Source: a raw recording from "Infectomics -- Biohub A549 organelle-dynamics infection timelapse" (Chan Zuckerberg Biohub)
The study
Live A549 human lung adenocarcinoma cells carrying fluorescent reporters are imaged over time on Mantis, a combined label-free and light-sheet microscope, to build a collection on organelle dynamics during infection. With this marker there are 45 fields of Zika virus at MOI 5 (five wells) and 9 uninfected fields (one well).

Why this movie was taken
It is one of the Zika fields, not chosen for what it shows. Left panel, fluorescence: green is SEC61B (endoplasmic reticulum), magenta is pAL17 (viral infection reporter). From general knowledge, not the record, such flavivirus sensors are anchored in the endoplasmic reticulum and move to the nucleus once cut by the viral protease. Right panel: label-free phase of the same field, one plane. 57 frames, 30 min apart, from 5 to 33 h after infection (taking the archive's hours as post-infection time); 0.260 µm per pixel. Nine frames are empty and shown black. Fluorescence is a projection that may miss part of the cell depth, shown at gamma 0.7 with fixed contrast; the brightest parts can saturate. Bleaching, drift and focus are uncorrected.

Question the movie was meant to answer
Do the endoplasmic reticulum, the reporter's location and brightness, and cell shape and number change over these hours, and when and in which cells?

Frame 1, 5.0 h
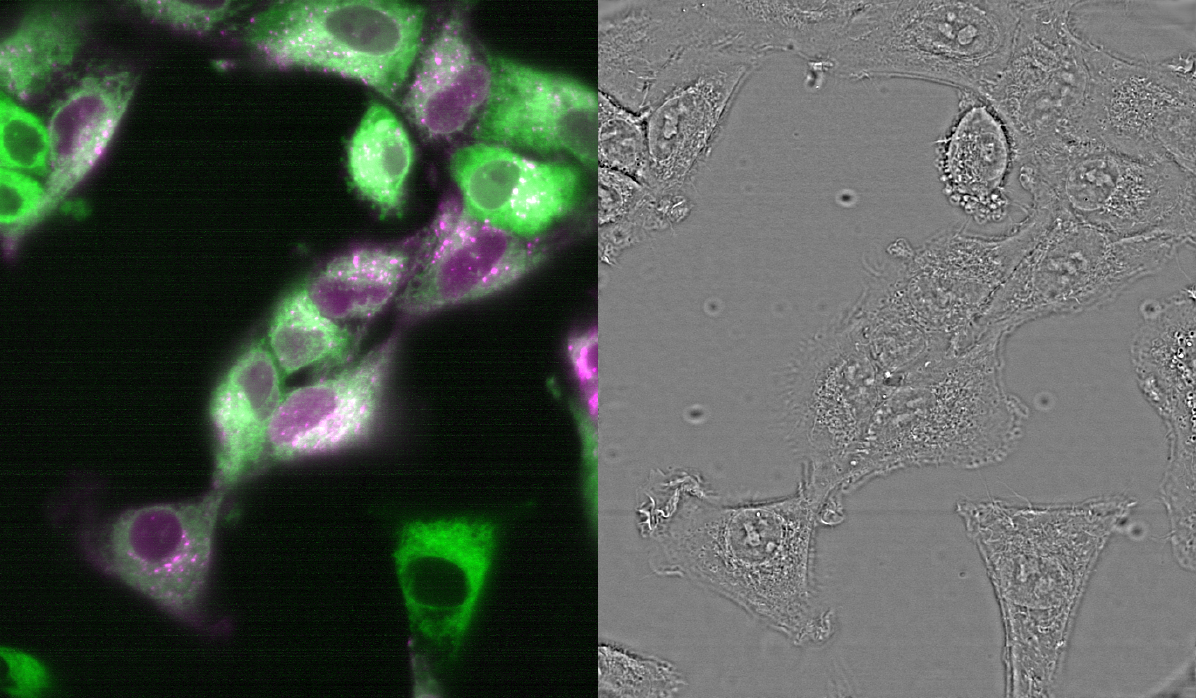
These A549 lung epithelial cells are probably still early in infection, with the endoplasmic reticulum (ER) largely intact. SEC61B belongs to the channel that threads new proteins into the ER, so it marks the membrane where Zika's polyprotein is made. In other work, Zika NS2B-NS3 protease cuts that polyprotein at the ER, and the virus gathers ER into replication compartments beside the nucleus (PMC10754076). If pAL17 resembles published sensors, which are anchored in the ER and carry a nuclear import signal, cleavage should send its fluorescent part into the nucleus (PMC9640912).

At 5 h, most cells are flat and attached in a loose chain with open space around them. SEC61B fills the cytoplasm around dark nuclei, fading into a fine mesh at thin edges, with no obvious collapse into one perinuclear mass. One compact cell with a blebbed edge, beside the upper group, may be stressed, rounding for division or poorly attached.

pAL17 expression differs widely between neighbours. Where it is strong it lies mainly in the SEC61B-rich cytoplasm and in bright puncta, perhaps lysosomes or aggregates, while nuclei are dimmer, about 0.6 to 0.9 of the cytoplasm in cells that could be measured. Uninfected fields look the same at 5 h, so this nuclear signal is baseline and the reporter is mostly uncut.

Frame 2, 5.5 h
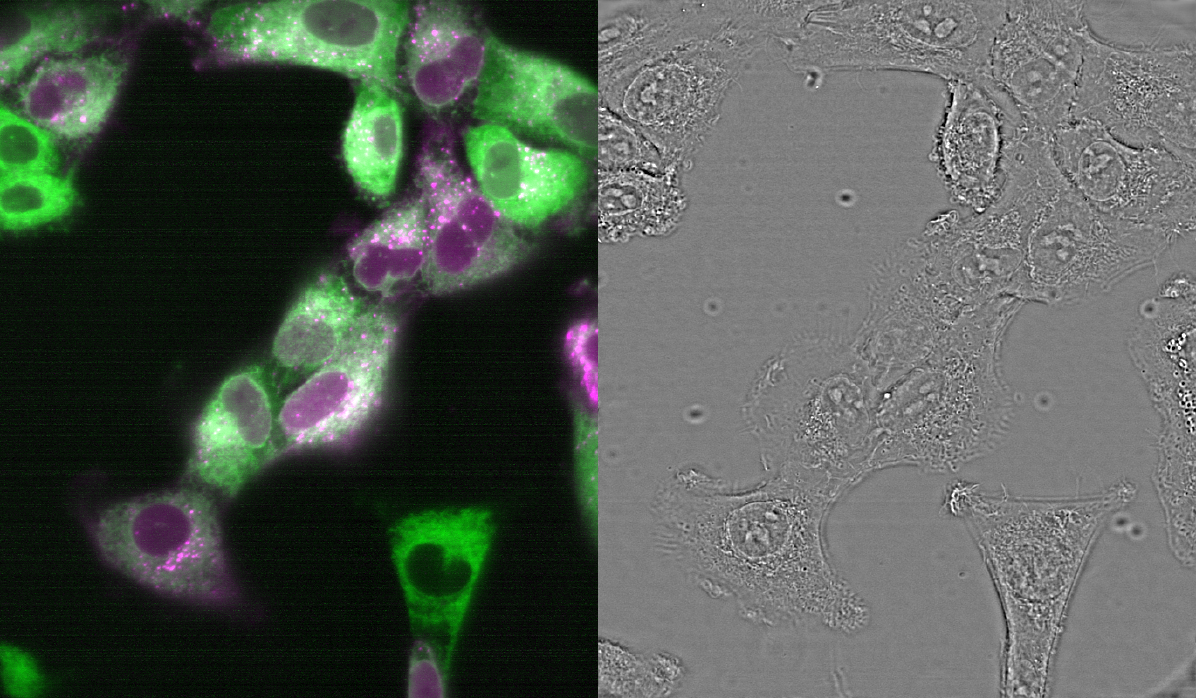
The cells are still behaving like healthy, motile epithelial cells, and nothing yet points to viral remodelling. In half an hour the chain shifts and loosens: cells in its middle and lower part push out broad, thin lamellae with ruffled edges, probably driven by actin. The compact cell has lost most of its blebs, lengthened and now reaches the cell above it, so it was more likely poorly spread or briefly contracted than dying or entering division.

SEC61B still forms a mesh around clear nuclei, so the ER follows these shape changes without collapsing. pAL17 stays mainly in the cytoplasm, with dimmer nuclei in the cells that express it and little anywhere in the same low neighbours, so differences between cells reflect expression rather than cleavage. In two adjoining pAL17-positive cells the nuclei now look distinctly two-lobed. Both were already elongated or indented, so bending as the cells move is plausible, though sharper focus may exaggerate it.

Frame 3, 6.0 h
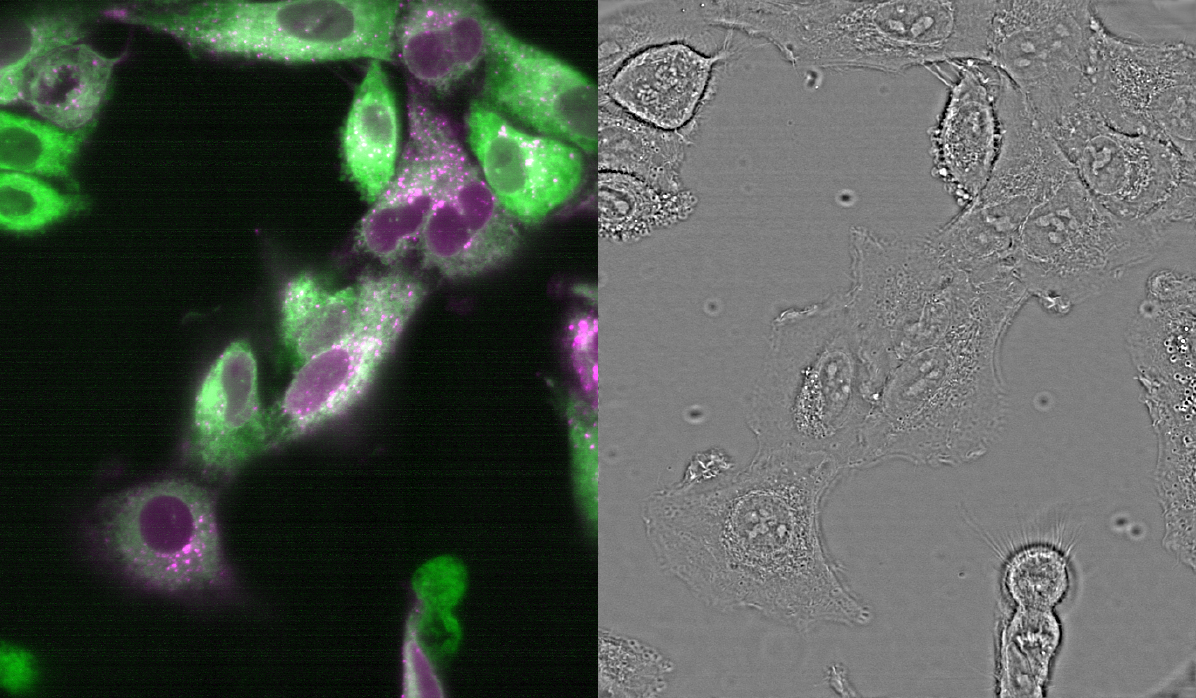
One cell at the upper left is probably entering mitosis. It has pulled in its edges into a thicker, refractile body, and its nuclear pAL17 has lost its clean boundary, leaving a mottled dark patch within a mixed SEC61B/pAL17 cytoplasm. That fits nuclear envelope breakdown, with nuclear reporter spilling out and condensed chromosomes excluding both proteins. This drop in nuclear pAL17 therefore says nothing about viral protease.

The isolated fan-shaped cell is most likely dividing. Within half an hour it has gone from flat, with a clear nucleus, to two rounded SEC61B-filled bodies joined at a narrow waist, and it no longer shows a bounded nucleus. A spray of fine retraction fibres marks where its former edge stayed attached, as in mitotic rounding. A sudden contraction could give a similar outline, but its neighbours' continued spreading argues against a general toxic effect.

Elsewhere, SEC61B remains a mesh around the nuclei and pAL17 shows no clear new nuclear entry. The lobed nuclei persist, making focus alone an unlikely explanation.

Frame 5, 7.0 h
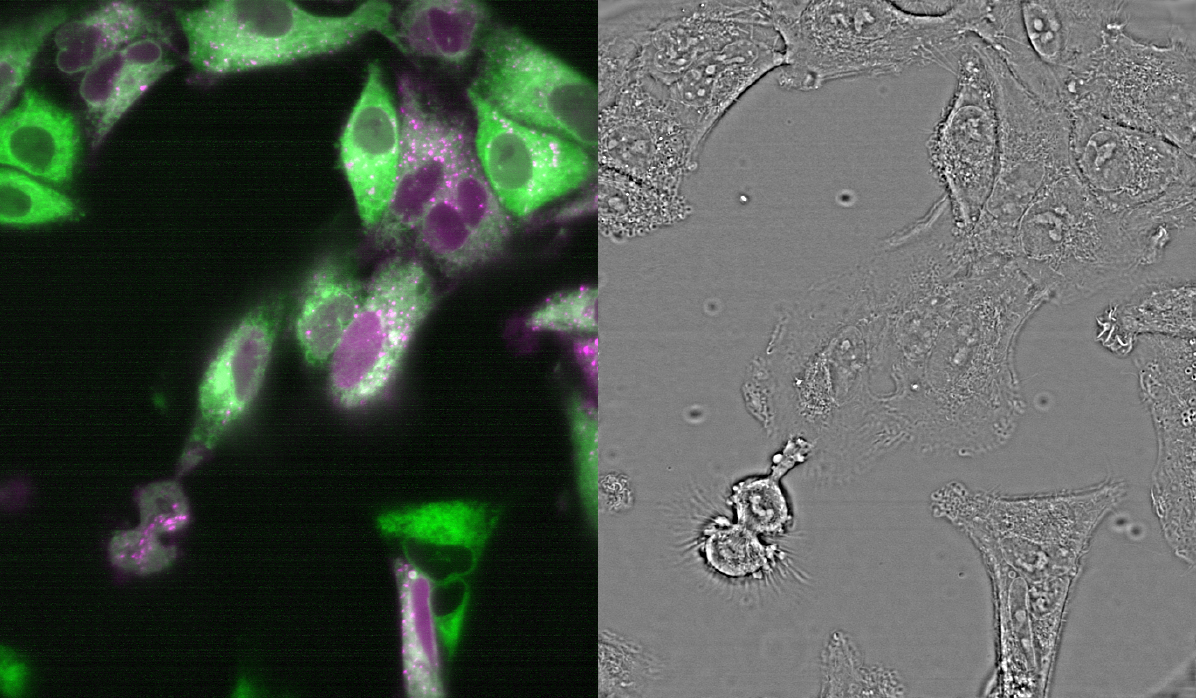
These cells are still cycling, with three divisions caught within an hour. The lowest cell of the chain loses its clear nuclear pAL17 by 6.5 h, as expected from nuclear envelope breakdown, and by 7 h has rounded into two bodies joined at a narrow waist, ringed by retraction fibres: cytokinesis. Its pAL17 puncta appear in both halves and near the waist.

The upper-left mitotic cell is now two spread daughters. pAL17 has already refilled their lobed nuclei, so some reporter can enter or be retained in nuclei without a new burst of viral cleavage; recent division may also explain other lobed nuclei.

The formerly fan-shaped cell completes its division: by 6.5 h its dumbbell is two flattening cells of unequal size, each with a SEC61B-rimmed nucleus and no visible pAL17.

Their ER re-forms quickly, and non-dividing neighbours show no ER collapse. In the brighter cell of the central pair, cytoplasmic pAL17 has faded until the nucleus nearly matches it (ratio about 0.9, from 0.6 at 5 h). That is too small a change to call infection, but it goes in the direction cleavage would produce.

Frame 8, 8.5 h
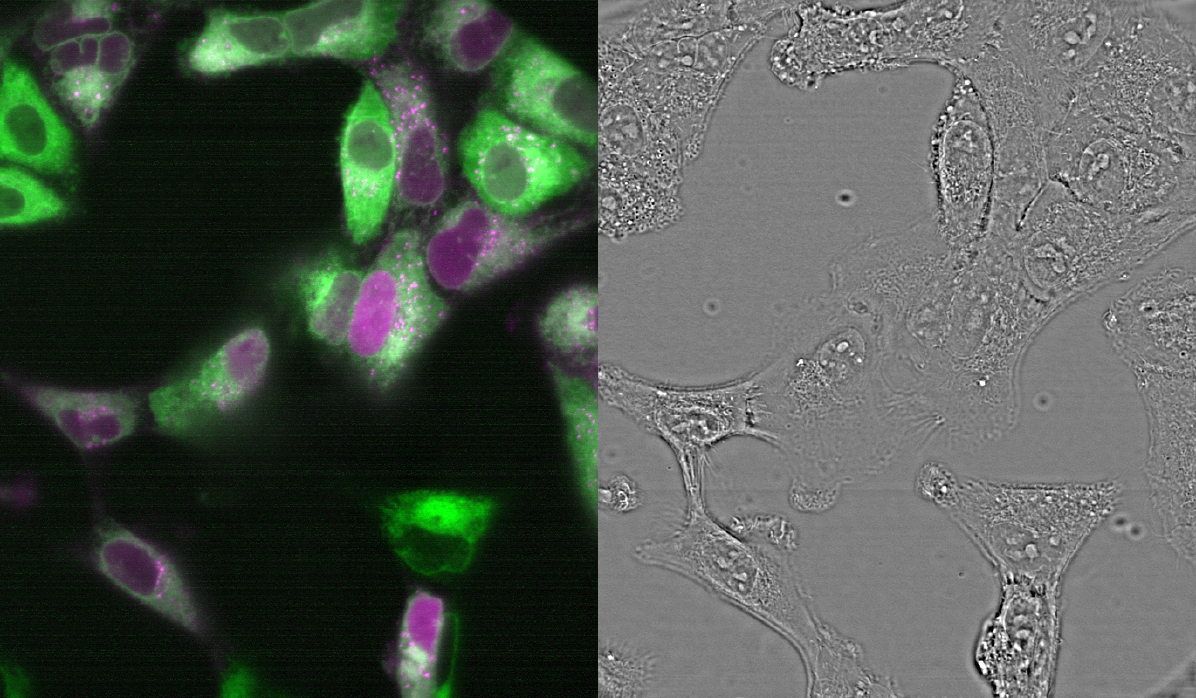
The population is still dividing and migrating, and pAL17 begins to change compartment. A fourth division completes in the upper row: a flat cell draws in by 7.5 h, is two bodies joined at a narrow waist by 8 h, and has become two cells with SEC61B-rimmed nuclei by 8.5 h. The lowest pair regain pAL17-containing nuclei within half an hour of cytokinesis, then crawl apart, trailing thin tethers that are probably stretched membrane or a lingering midbody bridge.

In the mid-chain cell, SEC61B gathers beside the nucleus and then spreads into a new lamella by 8.5 h. This reversible bunching follows cell shape, so it argues against a fixed viral compartment.

In the central pair, the brighter nucleus gains pAL17 without dividing while its cytoplasm loses it, so the nucleus becomes the brighter compartment by 8 to 8.5 h (about 1.3 times the cytoplasm). Early cleavage is the likeliest reading, because overall expression or thickness would raise both compartments; its neighbour is only about even. In other work with a similar dengue sensor, nuclear entry starts near 8 h (PMC9640912). A lower pAL17-positive cell contracts around a bounded nucleus, with SEC61B and pAL17 packed into a mass beside it and refractile, vacuole-like bodies from 7.5 h.

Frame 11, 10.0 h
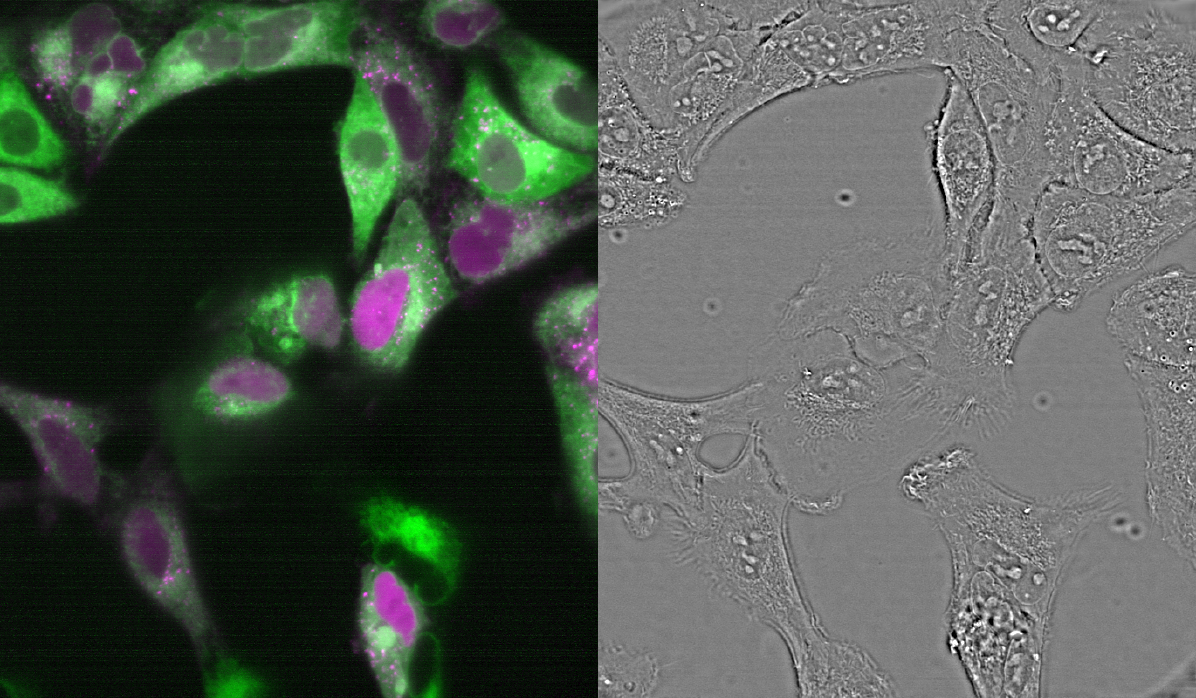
Several cells now show the first plausible signs of infection. The contracted lower cell keeps its bright, bounded pAL17 nucleus, now pinched in the middle, while SEC61B packs into compact round masses beside it and its cluster of vacuole-like bodies persists. In other work Zika both gathers ER beside the nucleus (PMC10754076) and causes vacuolation (PMC9555206), but contraction, stress or swollen endosomes could also explain this cell.

In the central pair, the high-pAL17 nucleus stays brighter than its cytoplasm as the cells separate. Its low-pAL17 partner develops coarse SEC61B strands around dark gaps, and its weaker reporter has also begun to favour the nucleus, at about 1.3 times the cytoplasm, as has that of the mid-chain cell. ER change and reporter movement therefore start together in this cell, though both are slight and thin, uneven spreading could roughen the ER.

Elsewhere the cells spread and move. The lower-left siblings broaden and touch again around a small gap, and the upper-row daughters flatten along a smooth edge. The upper-left daughters' nuclear lobes now look like separate bodies, suggesting faulty chromosome segregation rather than reporter cleavage.

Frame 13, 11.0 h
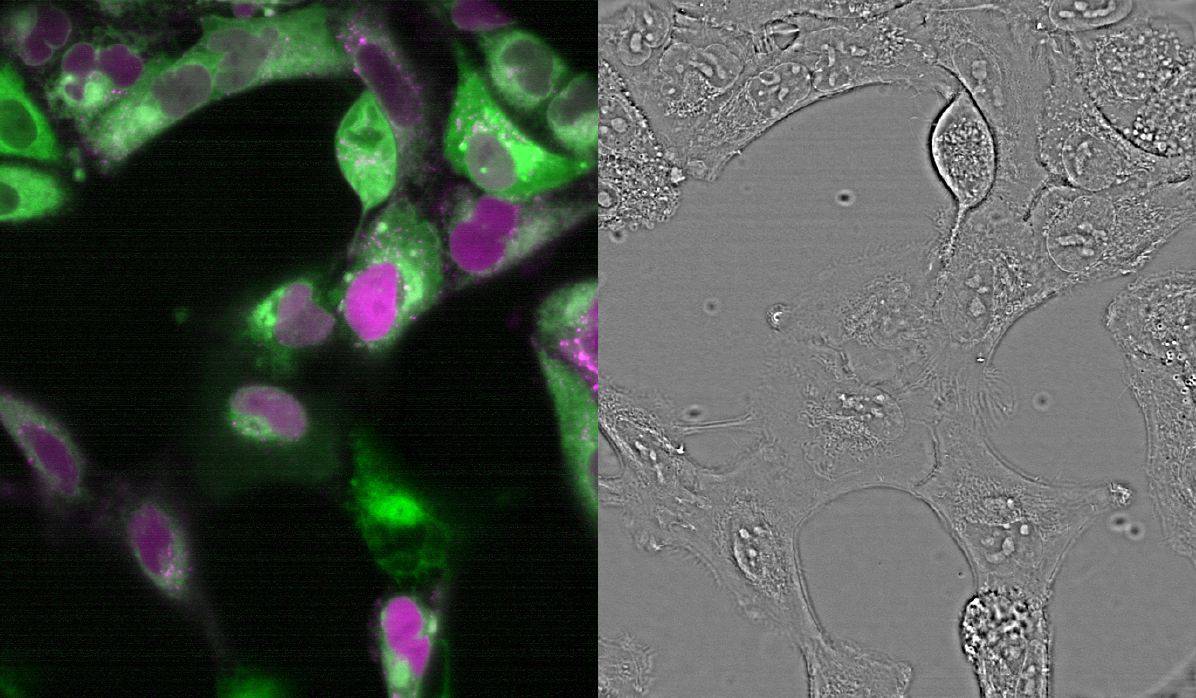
Cell division is still active while pAL17 moves into the nuclei of cells that are not dividing. The spindle-shaped cell below the upper row has probably entered mitosis: its bounded nucleus was still present at 10.5 h, but by 11 h it has thickened into a refractile body attached by tapered ends, and SEC61B surrounds irregular dark patches, as expected when the nuclear envelope breaks down and chromosomes exclude ER. At the upper right, a contracted, dumbbell-like cell at 10.5 h is probably dividing, with two separate nuclei there by 11 h.

The high-pAL17 central nucleus reaches about twice its cytoplasm, whose reporter keeps falling, so transfer from ER to nucleus is more likely than rising expression. The low-pAL17 partner stays near 1.3 and gathers its coarse SEC61B strands into a cap beside an indented nucleus. Viral ER clustering would fit, and reshaping during movement remains possible.

The lower candidate keeps its vacuole-like bodies and bright, pinched pAL17 nucleus while contracting further, so passing contraction is less likely. The SEC61B-rich cell above it extends until it meets the mid-chain cell by 10.5 h, helping to enclose a cell-free gap.

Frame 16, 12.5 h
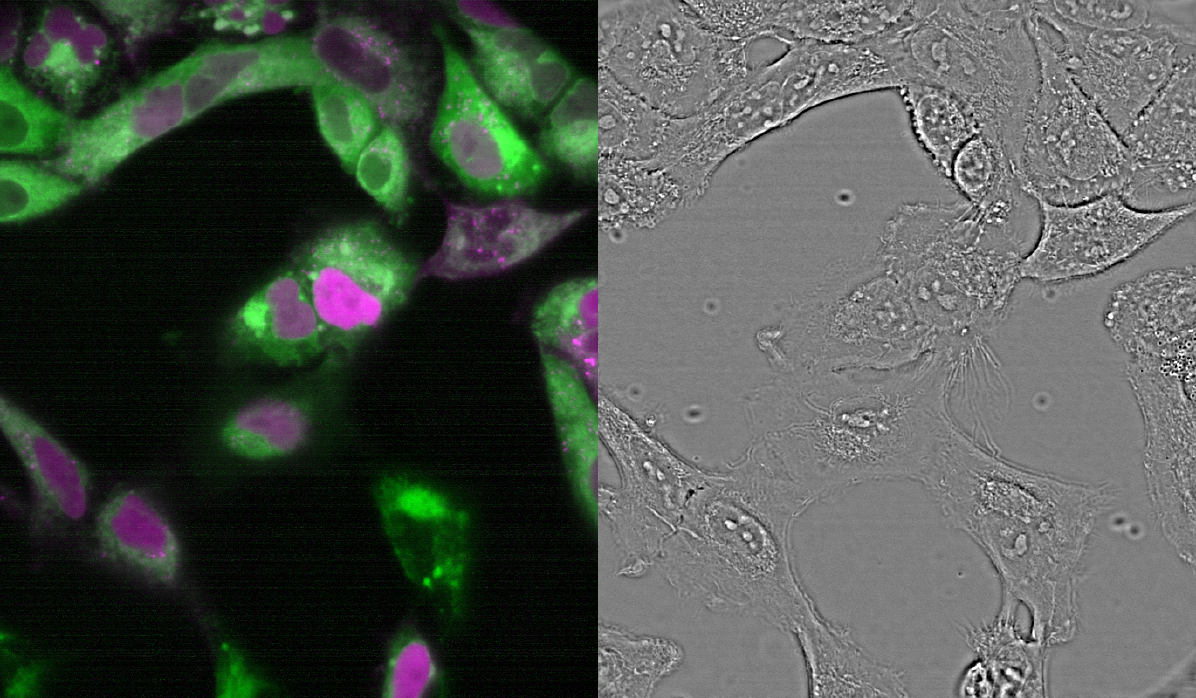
PAL17 is now leaving the ER for the nucleus in many cells, although some are still cycling. The nuclear signal reaches roughly two to three times the cytoplasm in both central cells, the mid-chain cell and a lower-left sibling, and 1.7 times in the SEC61B-rich upper-right cell; all were below 1 at 5 h. Uninfected cells at this hour keep nuclei dimmer than cytoplasm, so viral cleavage is the best explanation.

Mitosis can still mask it. The spindle-shaped cell rounds by 11.5 h, forms two apposed bodies by 12 h and becomes two daughters with SEC61B-rimmed, low-pAL17 nuclei by 12.5 h. Beside the central pair, a cell keeps its bounded, lobed nucleus until 12 h, then loses that boundary as it contracts; mottled pAL17 spreads through it, as expected of nuclear envelope breakdown.

The low-pAL17 central cell condenses its ER cap into a dense ball as it rejoins its partner. The SEC61B-rich cell in the lower chain also gains a dense mass beside the nucleus, with coarse strands and bright spots, though phase shows it still well spread. Having almost no visible pAL17, it offers no reporter test. The vacuolated cell's nucleus is no longer pinched, so that pinch was reversible.

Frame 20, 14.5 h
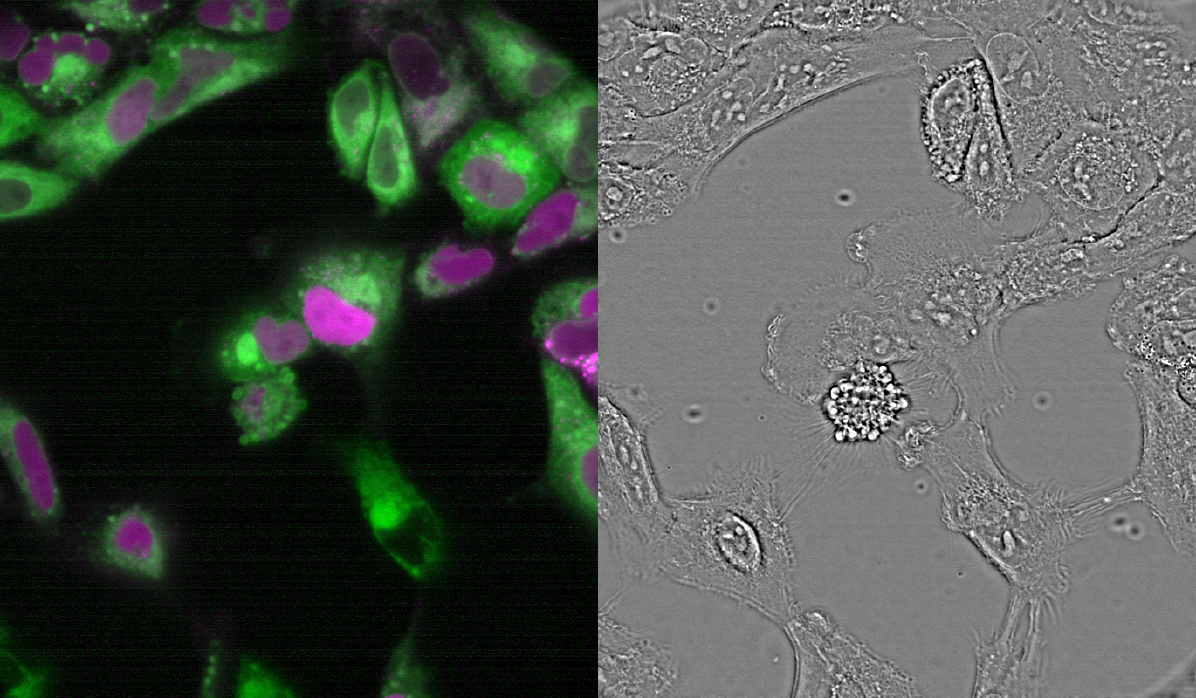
One cell abruptly enters a death-like state, after its reporter had already responded. The mid-chain cell below the central pair is still spread, with an intact elongated nucleus, at 14 h. By 14.5 h it is a ball of refractile blebs that contain SEC61B, its nuclear pAL17 shrunken and mottled and retraction fibres left behind. Its nuclear pAL17 had climbed from about 1.3 times the cytoplasm near 10 h to more than 2 by 13.5 h, and SEC61B had lain in a crescent beside the nucleus, so infection is a plausible cause. Apoptosis is likely; violent mitotic blebbing remains possible.

The low-pAL17 central cell keeps its ER in a dense ball beside the indented nucleus while remaining spread, and its nuclear pAL17 is now over twice the cytoplasm. ER remodelling and probable cleavage therefore coincide in one living cell. The lower-left cell's nucleus shrinks and turns sharply refractile, suggesting stress in a cell that is still attached.

The mitotic cell beside the pair divides by 13 h, and both daughters have pAL17-filled nuclei by 13.5 h. The vacuolated cell flattens and loses its vacuole-like bodies by 13 h before moving largely out of view, so vacuolation can reverse.

